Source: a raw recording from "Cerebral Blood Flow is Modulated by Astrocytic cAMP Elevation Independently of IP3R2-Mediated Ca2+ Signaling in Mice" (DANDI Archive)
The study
Astrocytes wrap the brain's blood vessels. The authors ask whether raising astrocyte cAMP changes vessel diameter, and whether this needs calcium release through the IP3 receptor type 2 (IP3R2). bPAC, a bacterial enzyme that makes cAMP under blue light, is expressed in mouse cortical astrocytes by AAV.

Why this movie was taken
It is one of many recordings comparing IP3R2 knockout and wild-type mice; nobody chose it for what it shows. It films an awake female IP3R2 knockout, 15 weeks old, with bPAC, through a one-photon macroscope over somatosensory cortex. Albumin-mScarlet labels blood plasma, so surface vessels are bright; neither cAMP nor calcium is shown. Left: fluorescence, fixed contrast. Right: smoothed change from the first 14 s, -5% (black) to +5% (white), mid-grey none. Bright lines along both walls mean widening, dark lines narrowing, one of each movement. Blue light is on at 14.2-15.2 s; its leak can dim all vessels then. Excerpt of raw frames 255-704 of 1600, 3 averaged per frame (0.6 s), 0-89.4 s. Small sideways shifts were corrected and broad brightness changes divided out; slow, even vessel brightening can come from background bleaching. Scale not recorded.

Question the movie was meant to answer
Does vessel diameter change after the light pulse in a mouse lacking IP3R2, and if so where, when and in which direction?

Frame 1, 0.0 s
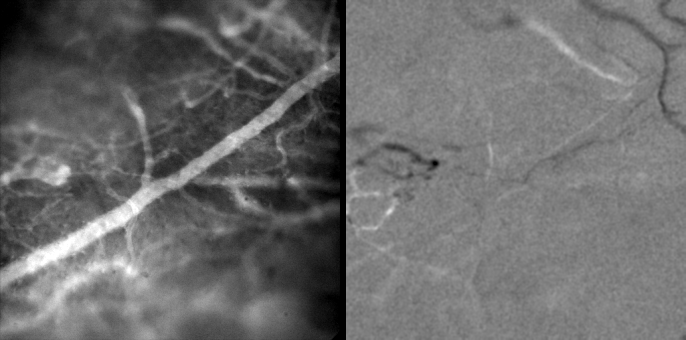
This is the surface circulation of an awake mouse's somatosensory cortex, in which pial arteries feed penetrating arterioles and capillaries, and venules drain into surface veins. Labelled albumin fills the plasma, so lumens are bright and red cells exclude the signal. The wide, straight trunk crossing the field, joined by a few side branches, could be a pial artery or a vein: flow direction is not visible, and its behaviour over time will be the better guide.

Arterial smooth muscle sets most vessel tone, while astrocyte endfeet around the vessels can release vasoactive signals. The blue pulse will drive bPAC to make astrocyte cAMP. Without IP3R2, the main route for calcium release from astrocyte stores is missing, so any diameter change would have to use another pathway.

Light is still 14 s away, and the bed is already fluctuating, as expected in an awake animal. A winding vessel near the trunk's upper end is dimmer than its baseline average, from narrowing or from red-cell-rich blood. A vessel beside it is brighter along its length, and neighbouring small-vessel loops on the opposite side are bright or dark as whole segments. Shifting red-cell content could explain these better than wall movement. The trunk's upper stretch has one bright and one dark edge, meaning slight displacement; its calibre is essentially at baseline.

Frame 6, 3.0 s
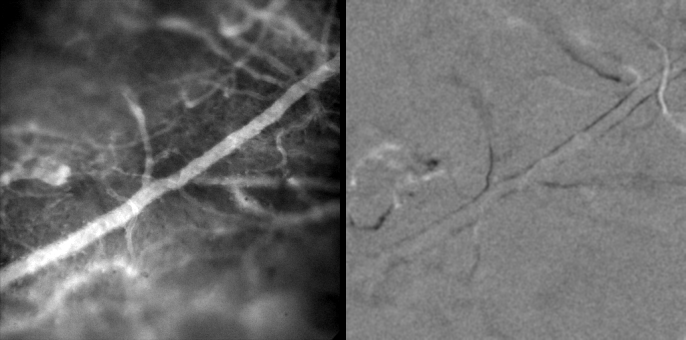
Still about 11 s before the light, the vessels are fluctuating spontaneously, so nothing here can be bPAC's doing. In the upper vessel that runs to the trunk's edge, plasma signal first drops at the far end; the dim stretch then advances toward the trunk over about 2.4 s, displacing the bright stretch ahead of it. This looks like red-cell-rich blood replacing plasma-rich blood, slow enough to follow by eye, as in a small venule. A bright hook at its end bends toward a neighbouring parallel vessel, and no matching change enters the trunk's lumen, so it may pass under the trunk or turn beside it instead of joining it.

The winding vessel flips from dim to bright, piece by piece, and the small loops also trade bright and dark segments. Shifting red-cell content explains this better than a change in wall tone.

The trunk brightens briefly, mainly along one wall, then shows dark lines along both walls, a narrowing of about 3% in its upper stretch and 2% lower down. Its two side branches darken with it, so the trunk and its branches change tone or pressure as one unit.

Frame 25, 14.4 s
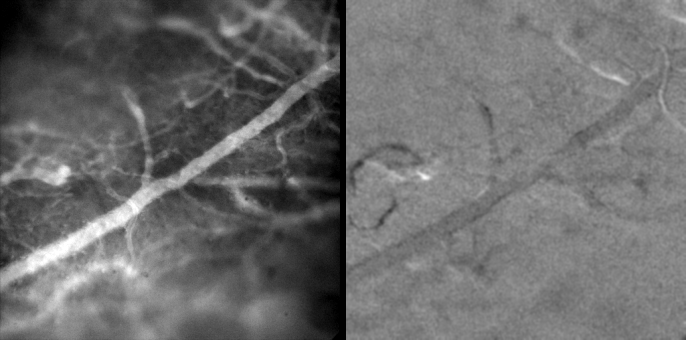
The blue light is now on, so bPAC should be starting to make cAMP in the astrocytes, but no vessel diameter response is visible yet. The trunk dims evenly across its whole lumen at 14.4 s instead of along its two walls, and several other vessels dim with it. This fits light leak rather than constriction.

Before the pulse the trunk was not quite still. After the narrowing at 3.0 s it recovered within 2 s, and around 9.6-10.2 s it widened by about 2% with faint lines along both walls, its side branches brightening slightly too. Any later response must exceed these spontaneous swings of about 2-3%. The winding vessel brightened at about 3.6, 7.2 and 10.8 s, a rhythm of roughly 3.6 s that was running before any light. The rhythm could come from vasomotion or from alternating plasma-rich and red-cell-rich blood.

In the upper vessel, bright plasma-rich blood appeared at the far end, filled the vessel by 12.6 s and now remains mainly near the trunk, again showing flow toward it. The small loops also traded bright and dark segments.

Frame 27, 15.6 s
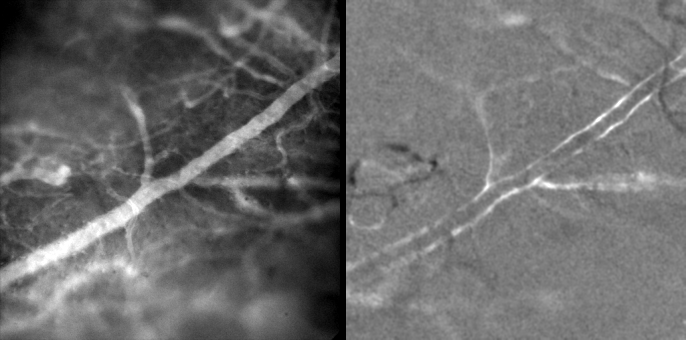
The trunk widens, the first change after the pulse that exceeds its spontaneous swings. While the light was still on at 15.0 s its lumen was dim, but its upper stretch already had a faint bright line along one wall and was about 2% wider. By 15.6 s bright lines follow both walls along most of its length, with widening of about 7% in the upper trunk and 4% lower down, so displacement alone cannot explain it. The side branch joining opposite brightens from the junction outward, and a branch on the other side also brightens, so the tree changes together.

Widening this fast suits a pial artery. In awake mice arteries reach peak dilation within a few seconds of even brief movements, while veins dilate over tens of seconds (PMC8802326). The trunk is therefore probably an artery whose smooth muscle relaxes, though a sudden pressure rise could stretch it too. bPAC can be quick: in neurons a cAMP-driven current peaked about 1.2 s after light onset (PMC8522238). Astrocyte cAMP acting without IP3R2 is therefore possible, but so is a startle movement or a direct response to the light. The winding vessel turns dark and the small loops keep changing, so vessels outside this tree do not share the response.

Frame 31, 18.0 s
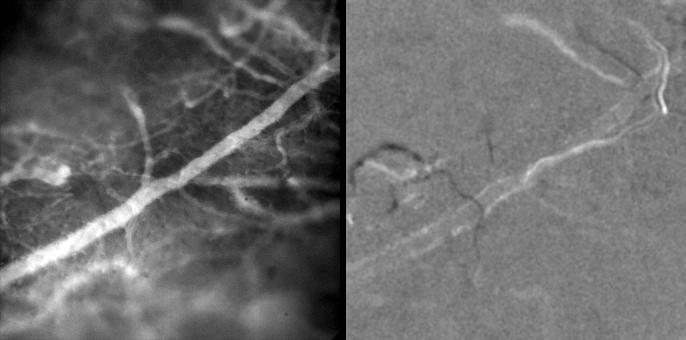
The trunk returns toward baseline calibre, so its early dilation was brief. In the upper stretch the widening falls from about 7% at 15.6 s to 3% at 16.8 s and 1% at 18.0 s, leaving a faint pair of wall lines lower down. The side branches lose their brightening too. In neurons, the cAMP signal made by bPAC halved over about 10 s (PMC8522238), so a dilation that halves within about 1.2 s suits a brief movement or a response to the light itself better than a sustained astrocyte signal, without excluding a later response.

The upper vessel refills with bright plasma from its far end toward the trunk, again showing its flow direction. Between 17.4 and 18.0 s, the winding vessel and its continuation brighten abruptly, and a bright streak follows the continuation onto the trunk's outline, where it bends sharply. That bend marks a separate vessel crossing over or under the trunk. At 18.0 s the stretch beside the trunk is already bright while the stretch next to the crossing is not, and the crossing itself carries two parallel bright lines, which could be two streams or slight widening. A thin vessel crossing the lower trunk darkens instead.

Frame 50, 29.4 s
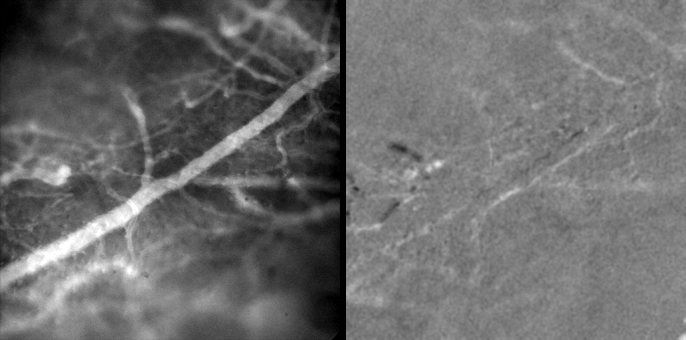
The trunk fluctuates weakly but gives no clear second response. It is near baseline at 19.8 s; by 24.0 s thin bright lines follow both walls and it is about 3% wider, with the two side branches slightly brighter. It relaxes by 26.4 s, widens by about 2% at 27.6 s, narrows by nearly 2% at 28.8 s and is near baseline again at 29.4 s, when one bright and one dark wall show slight displacement. These swings are about the size of those before the light. Delayed, IP3R2-independent cAMP signalling could hide among them but is not needed to explain them.

The winding vessel keeps its own rhythm, brightening near 18.6, 22.8 and 26.4 s, about as often as before the pulse, so the light has not visibly reset it. The streak that runs along and onto the trunk changes with it, which means a line inside the trunk's outline there need not mark movement of the trunk's wall. Next to the crossing, the continuation brightens last, at about 19.2 s, after the stretch beside the trunk, which suggests blood moving toward the crossing. The small loops show no sustained change in one direction.

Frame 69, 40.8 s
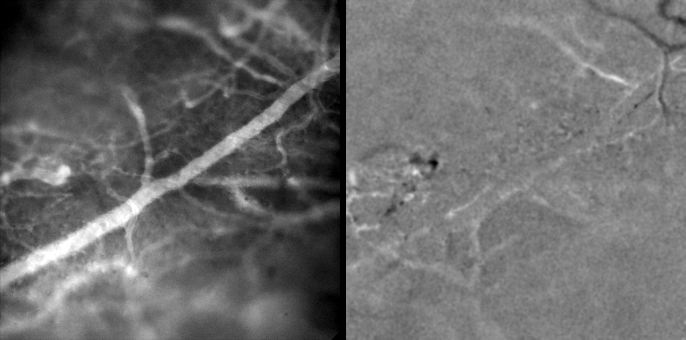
The trunk dilates twice more, clearly beyond its pre-light swings. It widens from 30.0 s to about 6% at 33.0 s, returns to baseline by 34.8 s, then widens again by about 5% at 36.0-36.6 s and is back at baseline by 38.4 s. The two side branches brighten and fade with it each time. Such brief, recurring episodes in one tree suit arterial tone following small movements or local activity better than sustained astrocyte cAMP signalling, without excluding a cAMP contribution.

The winding vessel does not belong to this tree. It is dark at 33.0 s while the trunk is wide, and bright with it at 36.6 s, which also argues against a shared focus shift. At 36.6 s it carries two bright lines side by side over the crossing, and by 37.2 s it is bright on both sides of the trunk. The dark phase then appears at the crossing at 37.8 s and reaches the broad upper stem at 38.4 s, so the change travels from the crossing toward the stem. If blood content carries it, the stem is where blood leaves, and two streams meeting at the crossing make this probably a venule; a spreading change in tone could look similar. It brightens again at 40.2 s and dims at 40.8 s.

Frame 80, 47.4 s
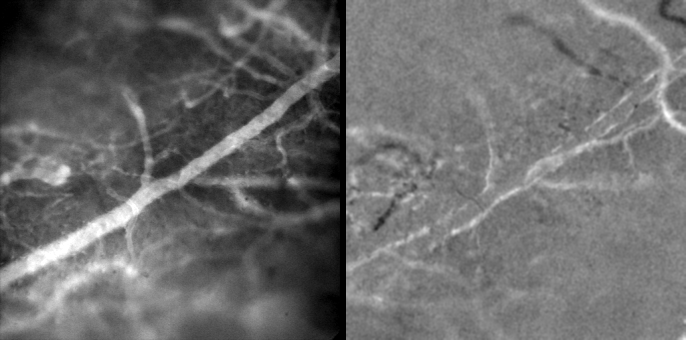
The winding vessel and the trunk brighten together at 47.4 s, about 32 s after the pulse, but the trunk's dilation is modest. Over the first few seconds the winding vessel only alternates: bright at 43.2-43.8 s, dark again at 44.4-45.0 s. At 45.0 s dark lines in the upper trunk go with a slight narrowing, below 2%. By 46.2 s faint bright lines follow both walls, and at 47.4 s the upper trunk is about 3% wider, roughly half its change at 15.6 or 33.0 s. The winding vessel turns bright across its whole width, and its continuation beside the trunk shows paired lines, which may be two streams or slight widening.

The two vessels coincide here, as they did at 36.6 s, but the winding vessel was dark during the dilations at 15.6 and 33.0 s. Because it brightens every few seconds on its own, such coincidences are expected by chance and do not require a shared pressure event. Delayed astrocyte cAMP signalling remains possible but is not shown.

The upper vessel turns dark from its far end, probably with red-cell-rich blood, after about 30 s of mostly bright filling. Some small loops darken too, so uniform brightening cannot explain the trunk's change.

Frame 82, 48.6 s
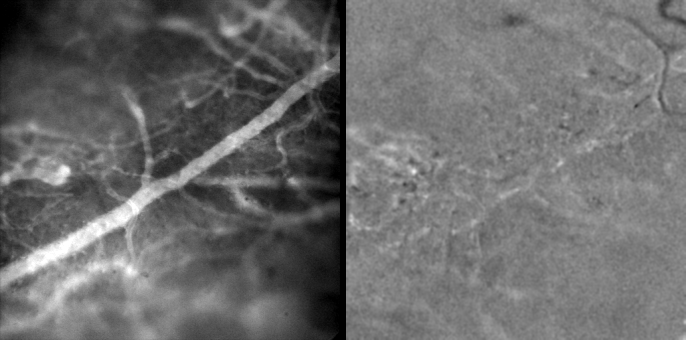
The trunk returns to baseline within about 1.2 s, and the winding vessel dims at the same time. By 48.0 s the trunk's wall lines have largely faded and the opposite side branch has nearly lost its brightening; at 48.6 s only scattered traces remain and the width is back at baseline. The continuation of the winding vessel beside the trunk still shows paired lines at 48.0 s, but these too are almost gone by 48.6 s.

The winding vessel itself goes from bright across its width to a thin dark line, completing one of the reversals it has made every few seconds since before the light. So fast a swing suits changing red-cell content, with a small calibre change possible. The trunk's short, shallow dilation gives no sign of sustained cAMP-driven relaxation.

In the upper vessel, the dark, probably red-cell-rich stretch moves toward the trunk and fades there, without a matching dark stream in the trunk's lumen. Some small loops switch from dark to bright.

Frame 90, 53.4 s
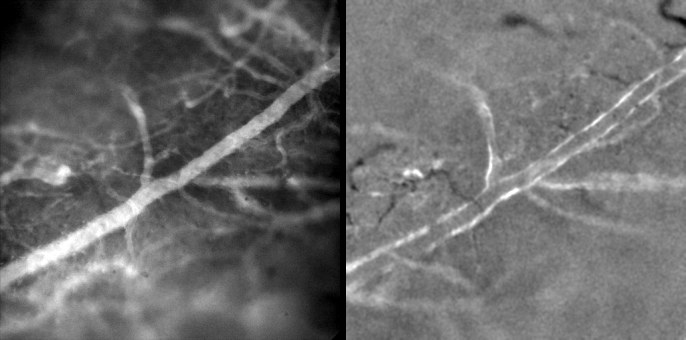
The trunk dilates again, about 38 s after the pulse, with the winding vessel out of step. The winding vessel is dark at 49.2 s, brightens from 50.4 s and peaks at 51.6 s across a broad width, while faint dark lines along the upper trunk's walls go with a narrowing of under 1%. By 52.8 s the winding vessel is thin and dark again although its continuation beside the trunk is still bright, and the trunk's wall lines are rising. At 53.4 s the upper trunk is about 6% wider and the lower trunk nearly as much, with both side branches bright along their length.

Widening of the whole tree within about 1.2 s fits an artery whose muscle relaxes, perhaps after a small movement or a burst of local activity. The winding vessel's earlier peak belongs to its own cycle of a few seconds, so the sequence does not show that it drives the trunk, and the opposite signs argue against a focus shift. Repetition suits spontaneous fluctuation, with a cAMP contribution unproven.

The upper vessel darkens from its far end to the trunk's edge by 51.6 s and then partly clears, probably as red-cell-rich blood passes.

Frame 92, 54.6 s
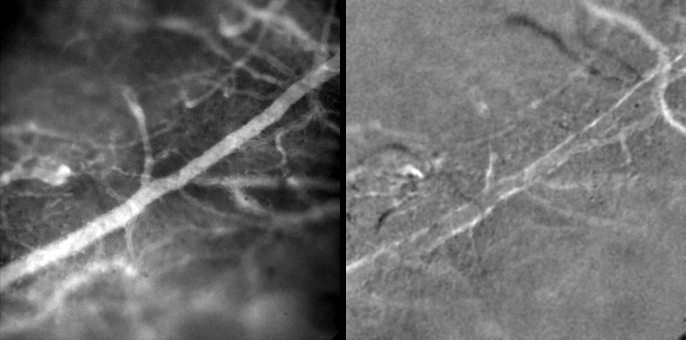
The trunk is relaxing from its dilation while the winding vessel brightens again, about 39 s after the pulse. At 54.0 s the winding vessel brightens on one side of the crossing and just beyond it; by 54.6 s it is bright across its width on both sides. Over the same 1.2 s the upper trunk goes from about 6% to 3% wider than baseline, and its side branches lose about half of their brightening.

The winding vessel last peaked at 51.6 s, so this is its next cycle on schedule, whatever the trunk is doing. That independence further argues against a single pressure event or focus shift. The upper trunk loses its line mainly along the wall beside the winding vessel's continuation, so slight displacement adds to the narrowing. The winding vessel brightens without clear paired lines, so plasma content may explain much of it. The trunk's decline still gives no sign of sustained cAMP-driven dilation.

In the upper vessel, a dark, probably red-cell-rich stretch lengthens toward the trunk, as before.

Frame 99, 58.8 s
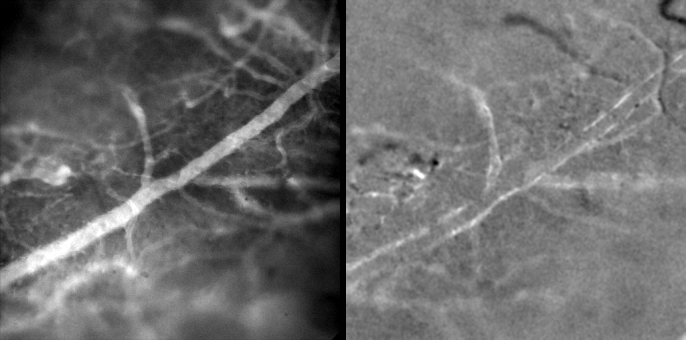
The trunk completes its relaxation and begins another dilation about 43 s after the pulse. It is still about 3% wide at 55.2 s, reaches baseline by 57.0 s and narrows by about 2% at 57.6 s, when a dark line follows one wall of the upper trunk and slight displacement may add to it. It then reverses within a second: at 58.8 s bright lines return along both walls, the upper trunk is about 3% wide, and both side branches are bright.

The winding vessel stays moderately bright from 54.6 to about 57.6 s, longer than its usual phase, and turns thin and dark at the crossing by 58.2-58.8 s. Its continuation beside the trunk stays bright after that, probably because plasma-rich blood occupies it separately. The opposite changes at 58.8 s look like coupling, but the winding vessel has also been in step with the trunk (36.6 and 47.4 s), so delayed inflow or squeezing is not established. Repeated returns to baseline still show no sustained dilation.

In the upper vessel, a dark stretch reaches the trunk's edge by 56.4 s and another follows, again showing flow toward the trunk.

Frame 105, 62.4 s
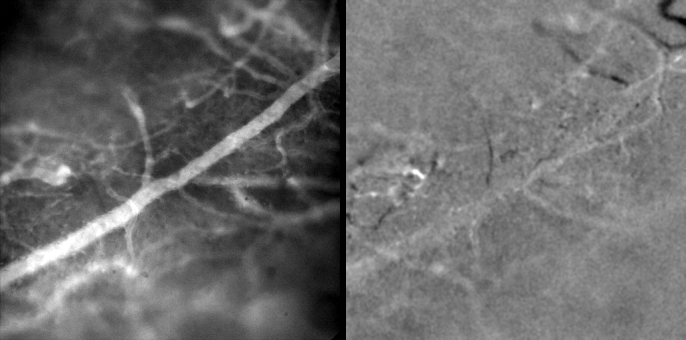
The trunk completes a larger dilation, widening over about 3.6 s and relaxing faster. From its narrow point at 57.6 s it reaches about 8% in the upper stretch and 5-6% lower down at 61.2 s, 46 s after the pulse, then falls to 4% at 61.8 s and to baseline by 62.4 s. The two side branches follow the same course, and a dark line along one of them at 62.4 s suggests slight narrowing or displacement. A shared, graded rise followed by abrupt recovery fits an arterial tree relaxing and then regaining tone.

The winding vessel has almost no swing of its own here: it is slightly dark as the trunk widens and near baseline, with faint brightness at the crossing, by 62.4 s. This dilation therefore has no clear counterpart in that vessel. A thin vessel crossing the lower trunk, brightening from 60.6 s, stays faintly bright too. The return to baseline still shows no sustained, cAMP-driven dilation.

In the upper vessel, the dark, probably red-cell-rich stretch shifts toward the trunk as its far end clears.

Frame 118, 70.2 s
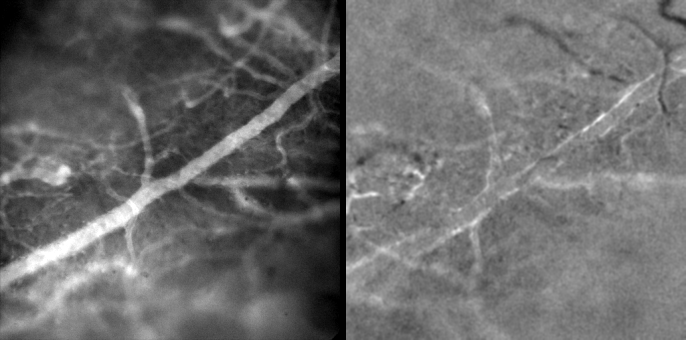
The trunk makes one small dilation and then starts a larger one about 55 s after the pulse, while the winding vessel completes a cycle between them. At 63.6 s the upper trunk is about 2.5% wider, little more than its swings before the light, with the winding vessel thin and dark beyond the crossing. The trunk is back near baseline at 64.8-66.0 s, when the winding vessel brightens, first at the crossing and then in its upper stem at 65.4 s. That vessel is dark again by 66.6-67.8 s. The trunk's wall lines build weakly from 68.4 s, and by 70.2 s it is about 4% wider with both side branches bright.

Almost 5 s separate the winding vessel's peak from the 70.2 s widening, against about 2 s at 51.6-53.4 s, so no fixed delay links them. The change again travels from the crossing toward the broad stem, and bright and dark lines lie side by side along it, which fits separate streams flowing together toward the stem. Repeated recovery of the trunk still gives no sign of sustained cAMP-driven dilation.

Dark, probably red-cell-rich stretches again advance from the upper vessel's far end toward the trunk.

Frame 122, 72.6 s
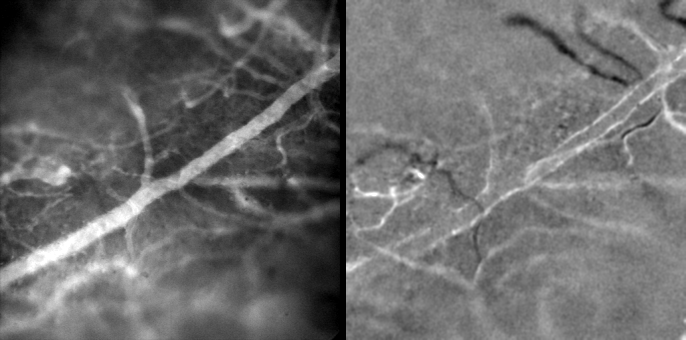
The trunk's dilation reaches about 9% in the upper stretch at 72.0 s, 57 s after the pulse, and this time the winding vessel brightens with it. That vessel is dark over the crossing at 70.2 s, nearly neutral at 70.8 s, and bright at the crossing at 71.4 s and in its upper stem at 72.0 s as paired lines strengthen along the trunk's walls. By 72.6 s its stem is fading while the stretch beyond the trunk is bright, and the trunk, down to about 6%, and its side branches begin to relax.

This in-step cycle confirms that the two vessels hold no fixed phase; an outside vessel squeezing the trunk, or slowly filling it, should not coincide with it one cycle and alternate the next. The first stretch of the winding vessel's continuation turns dark at 72.6 s although the parts on either side of it are bright, and dark lines lie beside bright ones at the crossing. Red-cell-rich and plasma-rich blood running side by side explains this best, as where venules join, with some displacement possible.

In the upper vessel, strong darkening from the far end lengthens toward the trunk, and a neighbouring vessel darkens too, probably with red-cell-rich blood. Sustained cAMP-driven dilation remains unproven.

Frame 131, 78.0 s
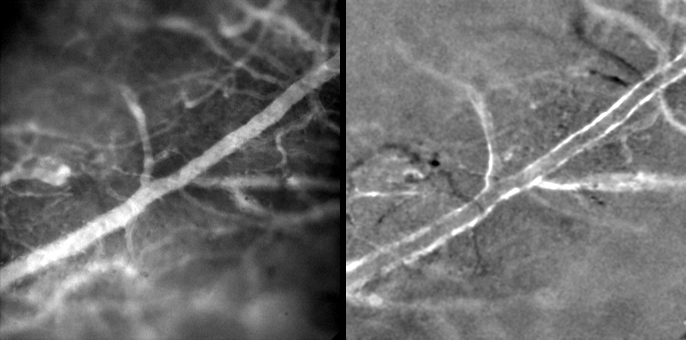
The trunk relaxes fully, then makes its largest and most abrupt dilation about 63 s after the pulse. It is slightly narrow at 74.4 s, when a side branch has a dark line, widens to about 3% by 76.2 s and 5% at 77.4 s, then jumps to about 14% in the upper stretch and 7% lower down at 78.0 s. Both side branches brighten strongly with it. The tissue shifts slightly at 77.4-78.0 s as the jump begins, so the animal probably moved, and movement-linked activity or pressure could have driven the dilation. So late and so brief a rise does not point to sustained cAMP signalling.

At 73.2 s the winding vessel's continuation brightens as one path along the trunk and into a vessel beyond, showing a separate vessel that crosses it. Over the next 0.6 s the brightness occupies only one side of the upper stem, as expected of a stream that stays unmixed after venules join. At 78.0 s the winding vessel is again strongly bright at the crossing and beyond the trunk, in step with the trunk this time.

The upper vessel's far end clears while darkness remains near the trunk, again showing flow toward it.

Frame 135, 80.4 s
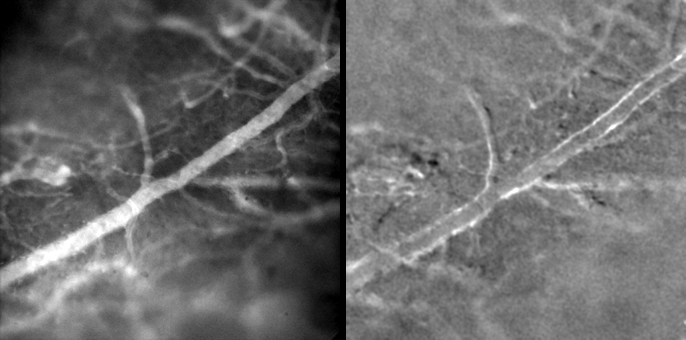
The trunk holds its largest dilation for nearly 2 s, then begins to relax about 65 s after the pulse. The upper stretch is 14-16% wider and the lower stretch 7-8% wider from 78.0 to 79.8 s; by 80.4 s these have halved, and the side branches have lost brightness too. The thinner upper part thus dilates relatively more, and the whole tree rises and falls together, as in an artery and its branches. The renewed relaxation shows no sustained cAMP-driven dilation.

At 79.2 s the tissue shifts slightly, giving many small vessels adjacent bright and dark edges, yet the trunk stays bright along both walls, so displacement cannot explain its widening. A smaller shift came with the jump at 77.4-78.0 s, so movement probably accompanied the whole episode, although cause and effect cannot be told apart.

The winding vessel peaks in its upper stem at 78.6 s, after the crossing at 78.0 s, and fades by 79.2 s while the trunk is still wide. Its swing is thus much shorter than the trunk's. In the upper vessel, the dark stretch reaches the trunk's edge at 78.6 s and largely clears by 80.4 s, probably as red-cell-rich blood moves on.

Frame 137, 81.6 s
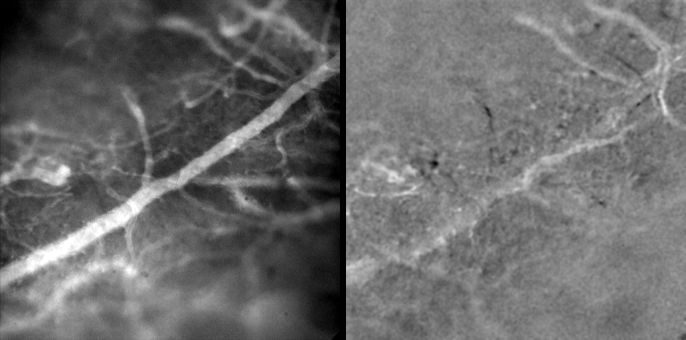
The trunk finishes relaxing as the winding vessel brightens, about 66 s after the pulse. The upper trunk is only about 2% wide at 81.0 s and slightly below baseline at 81.6 s; the side branches lose their brightening as well. One short dark line along a wall of the upper trunk suggests local narrowing or slight displacement. Relaxation from about 14% to baseline took under 2 s, so the trunk's muscle regains tone, or the distending pressure ends, quickly.

The winding vessel lights up at 81.6 s, with paired lines at the crossing that may be two streams or slight widening. Its continuation now forms a continuous bright path beside and onto the trunk and brightens fairly evenly across its width, so plasma-rich blood may contribute as much as calibre. Since it has been both in and out of step with the trunk, this is probably its own cycle. The trunk's return to baseline still shows no sustained cAMP-driven dilation.

In the upper vessel, bright plasma now extends from the far end almost to the trunk, ending a spell of more than 30 s in which it was mostly dark.

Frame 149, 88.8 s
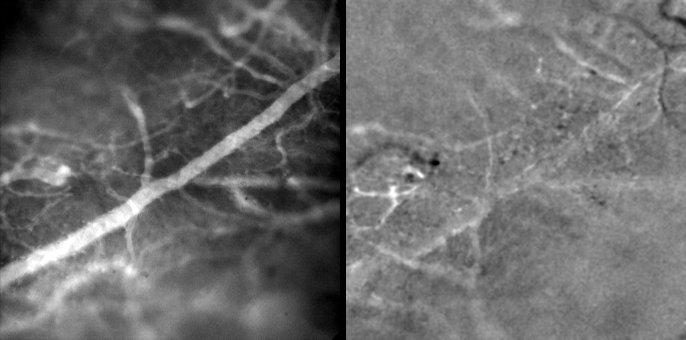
The winding vessel swings through three more bright phases while the trunk stays within about 2% of baseline, about 67-74 s after the pulse. It peaks at 82.2 s, together with the continuation that runs onto the trunk, bends sharply and leaves again as one path. At 82.8 s the first stretch of that continuation is dark although the parts on either side remain bright, and at 83.4 s it is bright again. At 84.0 s the crossing carries a bright and a dark line side by side without a matching shift of the trunk, which suggests plasma-rich and red-cell-rich streams running together, or local displacement. The vessel brightens again at 85.8 s and at 87.0-87.6 s, then is thin and dark at the crossing by 88.8 s.

The trunk shows only diffuse brightening and weak, broken wall lines, so the winding vessel can cycle strongly without the trunk dilating. The two are therefore largely independent, as expected if one is an artery and the other probably a venule fed by separate branches. Some small loops stay bright from 84.0 s while an arching neighbour stays dark, probably from differing red-cell content.

Late in this excerpt the trunk's calibre is near baseline. This trial alone shows no sustained dilation attributable to astrocyte cAMP, though brief effects cannot be excluded.

